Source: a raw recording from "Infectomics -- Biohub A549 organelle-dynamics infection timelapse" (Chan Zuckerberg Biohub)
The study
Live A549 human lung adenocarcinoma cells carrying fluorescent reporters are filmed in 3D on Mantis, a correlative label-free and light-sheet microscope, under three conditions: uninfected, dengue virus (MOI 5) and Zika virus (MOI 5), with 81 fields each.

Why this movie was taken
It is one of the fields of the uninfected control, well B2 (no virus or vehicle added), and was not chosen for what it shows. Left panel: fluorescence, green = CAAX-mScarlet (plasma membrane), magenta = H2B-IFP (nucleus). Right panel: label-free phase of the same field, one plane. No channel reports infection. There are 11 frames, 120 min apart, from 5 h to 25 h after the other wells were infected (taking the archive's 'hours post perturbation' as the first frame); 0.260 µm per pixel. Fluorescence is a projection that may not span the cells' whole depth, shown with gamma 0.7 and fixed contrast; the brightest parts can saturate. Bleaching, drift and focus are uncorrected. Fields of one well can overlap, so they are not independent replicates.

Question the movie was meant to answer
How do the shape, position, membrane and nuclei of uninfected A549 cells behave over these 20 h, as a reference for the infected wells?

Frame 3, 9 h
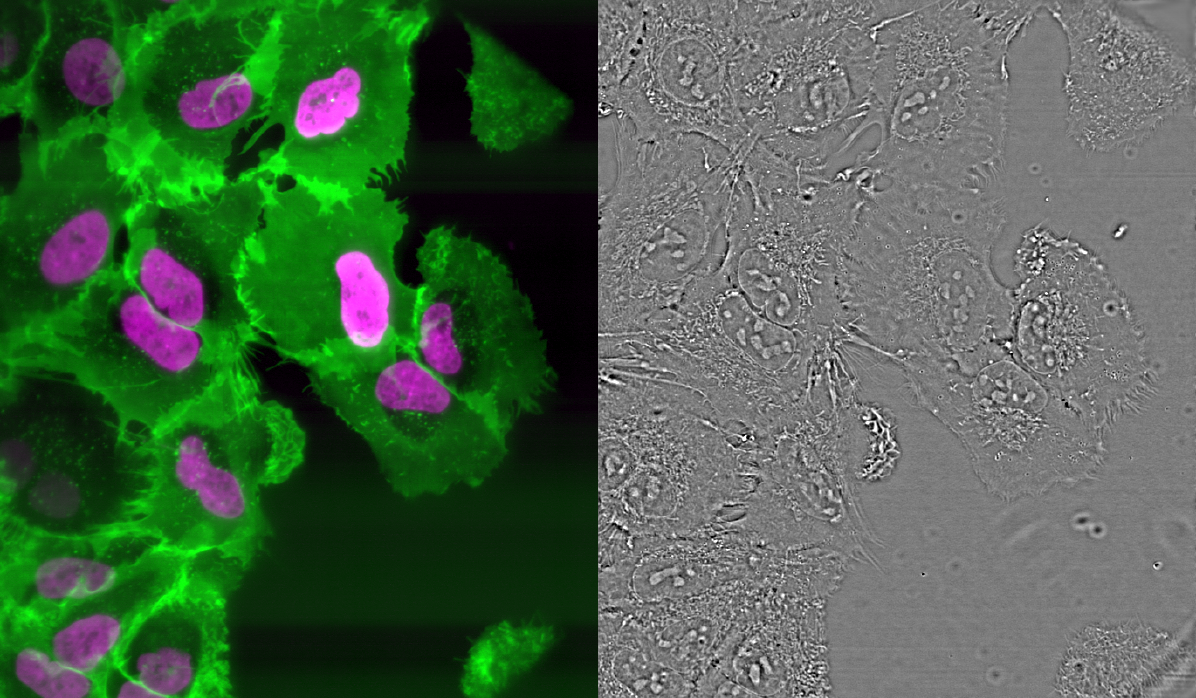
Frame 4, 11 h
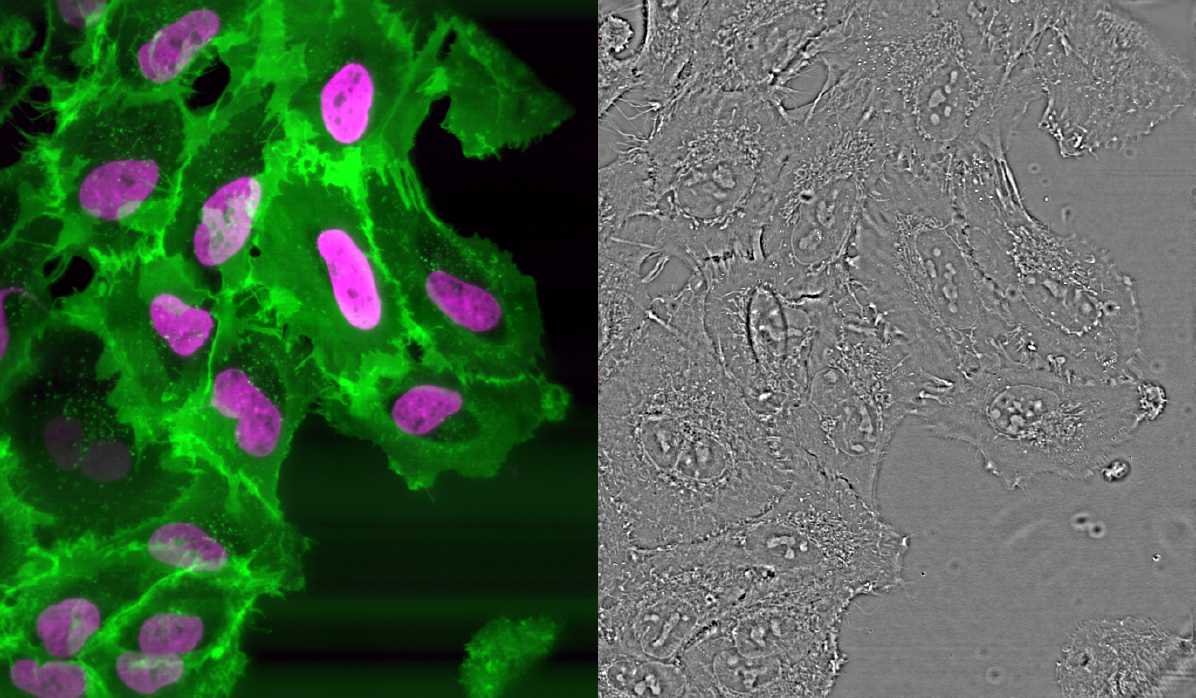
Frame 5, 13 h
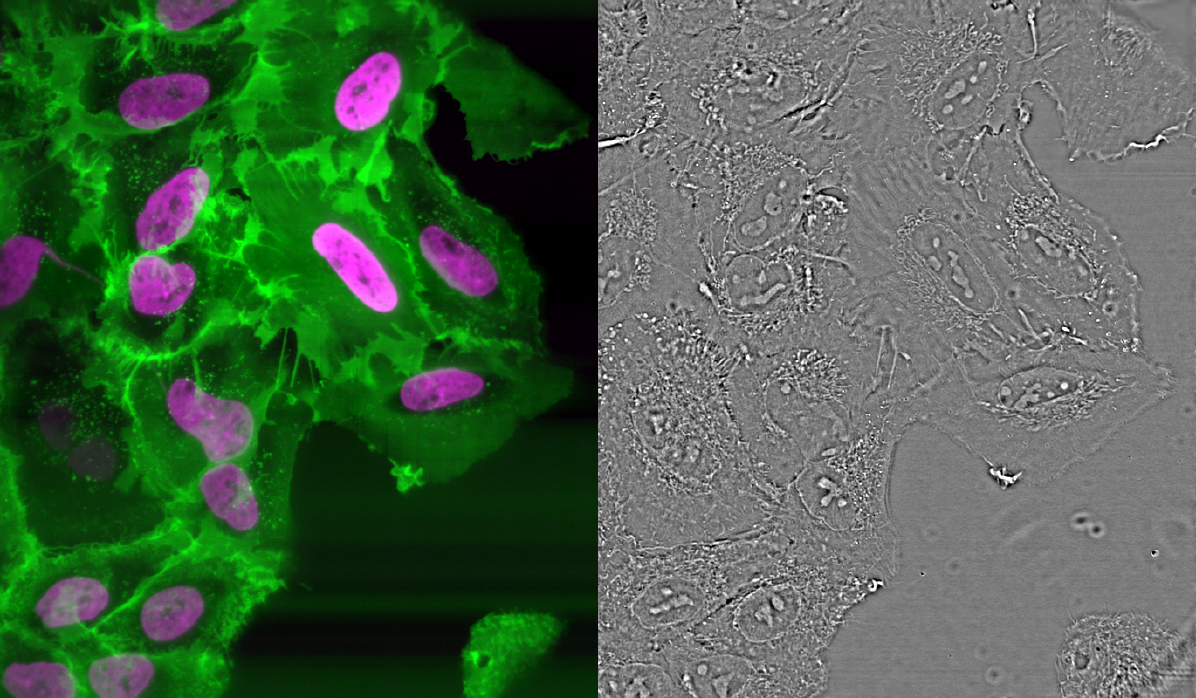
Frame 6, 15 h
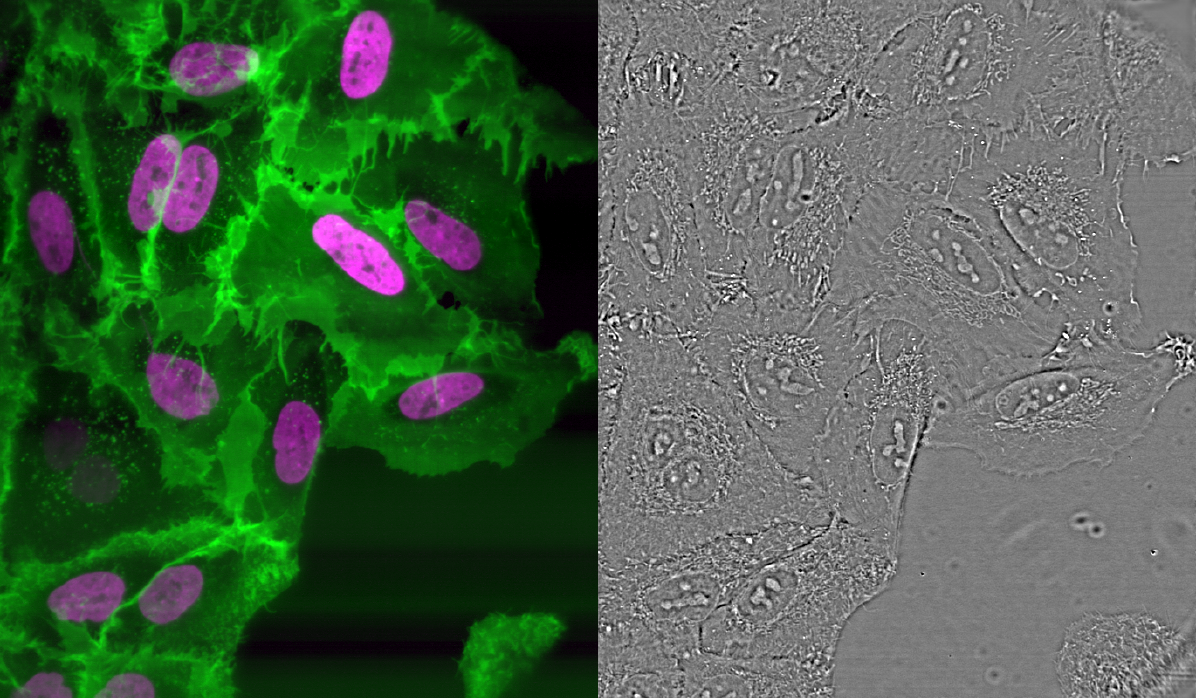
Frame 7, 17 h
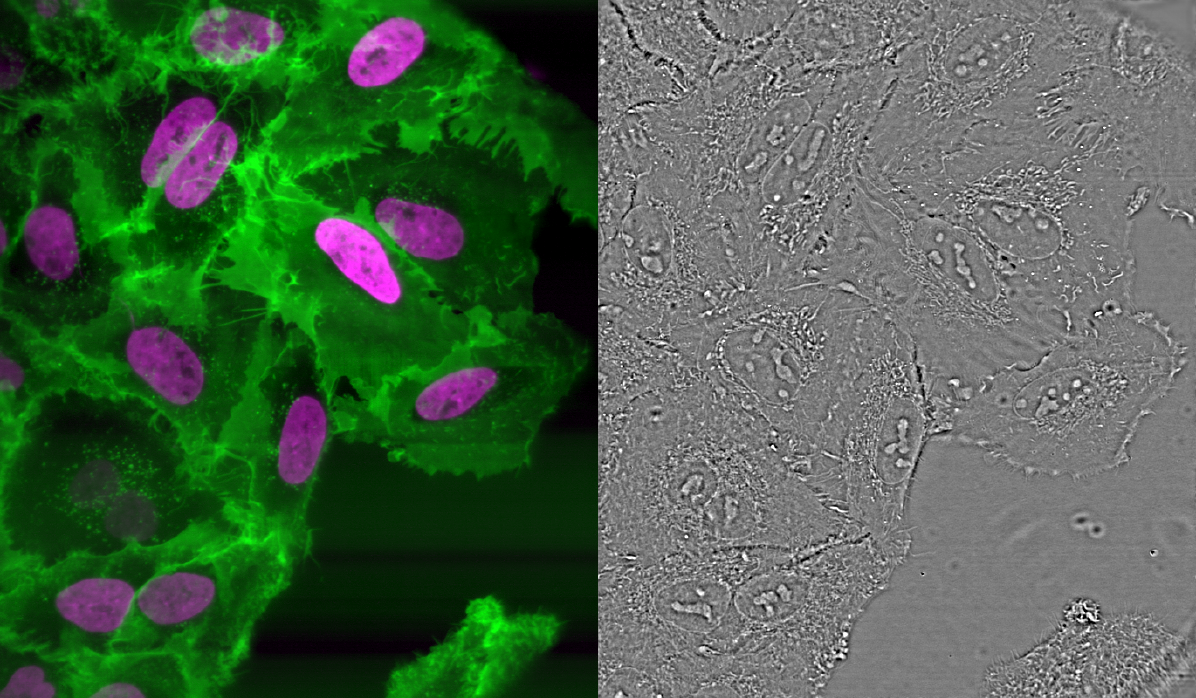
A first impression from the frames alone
A chromatin bridge lasts at least 14 h of interphase while migrating sisters repeatedly lengthen and shorten it. An H2B-positive thread links two interphase nuclei from 9 h to at least 23 h. Earlier notes give its span as about 55-60 µm at 11 h, 45 µm at 13 h, 35 µm at 15 h, 22-24 µm at 17-21 h, 33 µm at 23 h and 54 µm at 25 h. It bends at 13 and 21 h, carries a bead with a dim side strand at 19 h, and ends in a drawn-out nuclear tail. Bridges are usually described as lengthening until they break or are cut. Here crowding in a cohesive sheet seems to bring the sisters back together and unload the thread. That neighbours set bridge lifetime by limiting separation is inference. Continuity at 25 h is uncertain.

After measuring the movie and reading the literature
DNA bridge between cells shortens and re-lengthens
In an uninfected lung-cancer cell layer, one thin DNA thread joining two nuclei was seen over 14 hours or more while the cells came closer together and then moved apart again; that short bridges last is already published, and nothing here shows that crowding by neighbours caused the return.

The first reader saw an H2B-positive thread joining two interphase nuclei in an uninfected A549 sheet. The thread is real. The overlapping field 006001 contains both nuclei throughout and shows it in separate images, with tapered nuclear roots. Contrast along the path beat all 80 non-bridge nucleus pairs at 16 of 16 field-times. It does not follow the membrane signal, though at 9 and 11 h it runs along a membrane ridge across a third cell.

Three parts of the claim are weaker. An unbroken thread is not shown throughout: both fields have a gap of about 19-24 µm at 13 h, 25 h is unresolved, and a dim 16 µm stretch occurs at 9 h. The clear thread at 17 h in 006001 makes a break at 13 h unlikely, not excluded. The length change is a single excursion, not repeated: 60 µm at 11 h, 22-23 µm at 17-21 h, 33 µm at 23 h, 54 µm at 25 h, the fields agreeing within about 2 µm. And sister identity is inferred, since no division was filmed.

Projection, not averaging, is the main hazard. It cannot invent the thread in two fields, but it may hide parts outside the projected depth, which could explain the gaps, and it flattens loops in depth. Fixed display contrast and gamma affect brightness, so spans are safer than intensities. Two-hour sampling could hide brief slack or breakage. The path looks nearly straight, but unrelated nuclei traced the same way give similar ratios, so tautness is not proven.

Crowding is untested as a cause and the available measures mostly oppose it. Neighbour count stays at five while the span halves and doubles, and is if anything higher when the bridge is long; only closure of the last free space agrees. The other bridge-like pair, in the closed sheet of 008005, moved from 18 to over 100 µm apart in 6 h and did not return. Ordinary reversal of migration is the simpler default, with a pull from the tether possible.

The record has no paper. The main point is established: Umbreit et al. report a median bridge life of about 10 h, almost no breakage when extension is held under 50 µm, and rare breakage in less motile lines. A bridge kept within about 60 µm and seen over 14 h or more fits that. What remains is one bridge that shortened nearly threefold and lengthened again: a modest new case, to be checked in the raw stacks. Nothing follows about infection: one Zika field showed no thread and no dengue field was opened.

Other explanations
1. Crowding unloads the thread (first reader): 0.2. Against: nuclei within 50 µm stay at 5 from 13 to 25 h while span goes 47-22-54 µm; span against nuclear area fraction rho -0.05 (p 0.90); neighbour count, if anything, is higher at long spans (rho +0.59, p 0.09), opposite to the claim; n 9 serial points; the pair in the nearly closed sheet of 008005 separated beyond 100 µm. For: cell-free fraction near the bridge falls from 5.1% (9 h) to 0.5% (17 h) and is 3.7% at 25 h, and the pair is closest when it is low.
2. The tether pulls the cells back: 0.2. For: tapered roots. Against: they part again; no force test is possible here.
3. Ordinary reversal of migration: 0.6; nuclei move about 1-11 µm/h. No tracked set of untethered sisters was measured, so this is a default, not a result.
4. Broke at 13 h, tails later overlap: 0.2. For: gaps of about 19-24 µm in both fields. Against: no dim stretch at 17 h in 006001, though 4.1 µm in main.
5. Membrane tube or bleed-through: under 0.03.
6. Unrelated nuclei whose tails met: 0.05.

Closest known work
Nearest: PMC7347108 (opened at passages), Umbreit et al. Interphase bridges have median lifetime about 10 h; less motile lines almost never extend beyond 100 µm and rarely break before the next mitosis; short micropatterns limiting extension to under 50 µm almost completely block breakage (<10%); taut segments stretch while slack ones retract. Same: a short bridge lasts many hours when separation is limited. Different: induced bridges, GFP-BAF, imposed confinement; here one spontaneous bridge in an A549 sheet with H2B. Left as new: only the net shortening then re-lengthening of one bridge, which I did not find in the passages read (supplement and movies not read).
PMC8505897 (opened): bridges break in mitosis or persist to interphase; says the BAF signal, unlike other reporters, is not compromised by stretching, which fits dim mid-thread H2B.
PMC12528419 (opened): nuclei joined by bridges are under tension; no reversible length record in passages read.
PMC8160109 (opened): review of mechanical and TREX1 severing.
PMC4718638, PMC2851613, PMC12940321: abstracts only.

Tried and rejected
First continuity test with a laterally shifted null: thresholds inflated at 13, 15 and 21 h, probably by nearby nuclei; replaced by 80 non-bridge nucleus pairs. That stricter test lowered continuity at 9 h (0.99 to 0.69) and raised it at 13, 15 and 21 h. A first version printed nothing. Integrated chromatin in the thread: totals vary several-fold and some are biased by nearby nuclei. Longest-dark-run measure of a check: too lenient. Path/chord as proof of tautness: rejected because unrelated pairs give a similar ratio. Main at 9 and 11 h: left nucleus is cut by or outside the frame. Phase picture failed, so no phase evidence. First overlap search locked onto an edge strip; redone in a check.

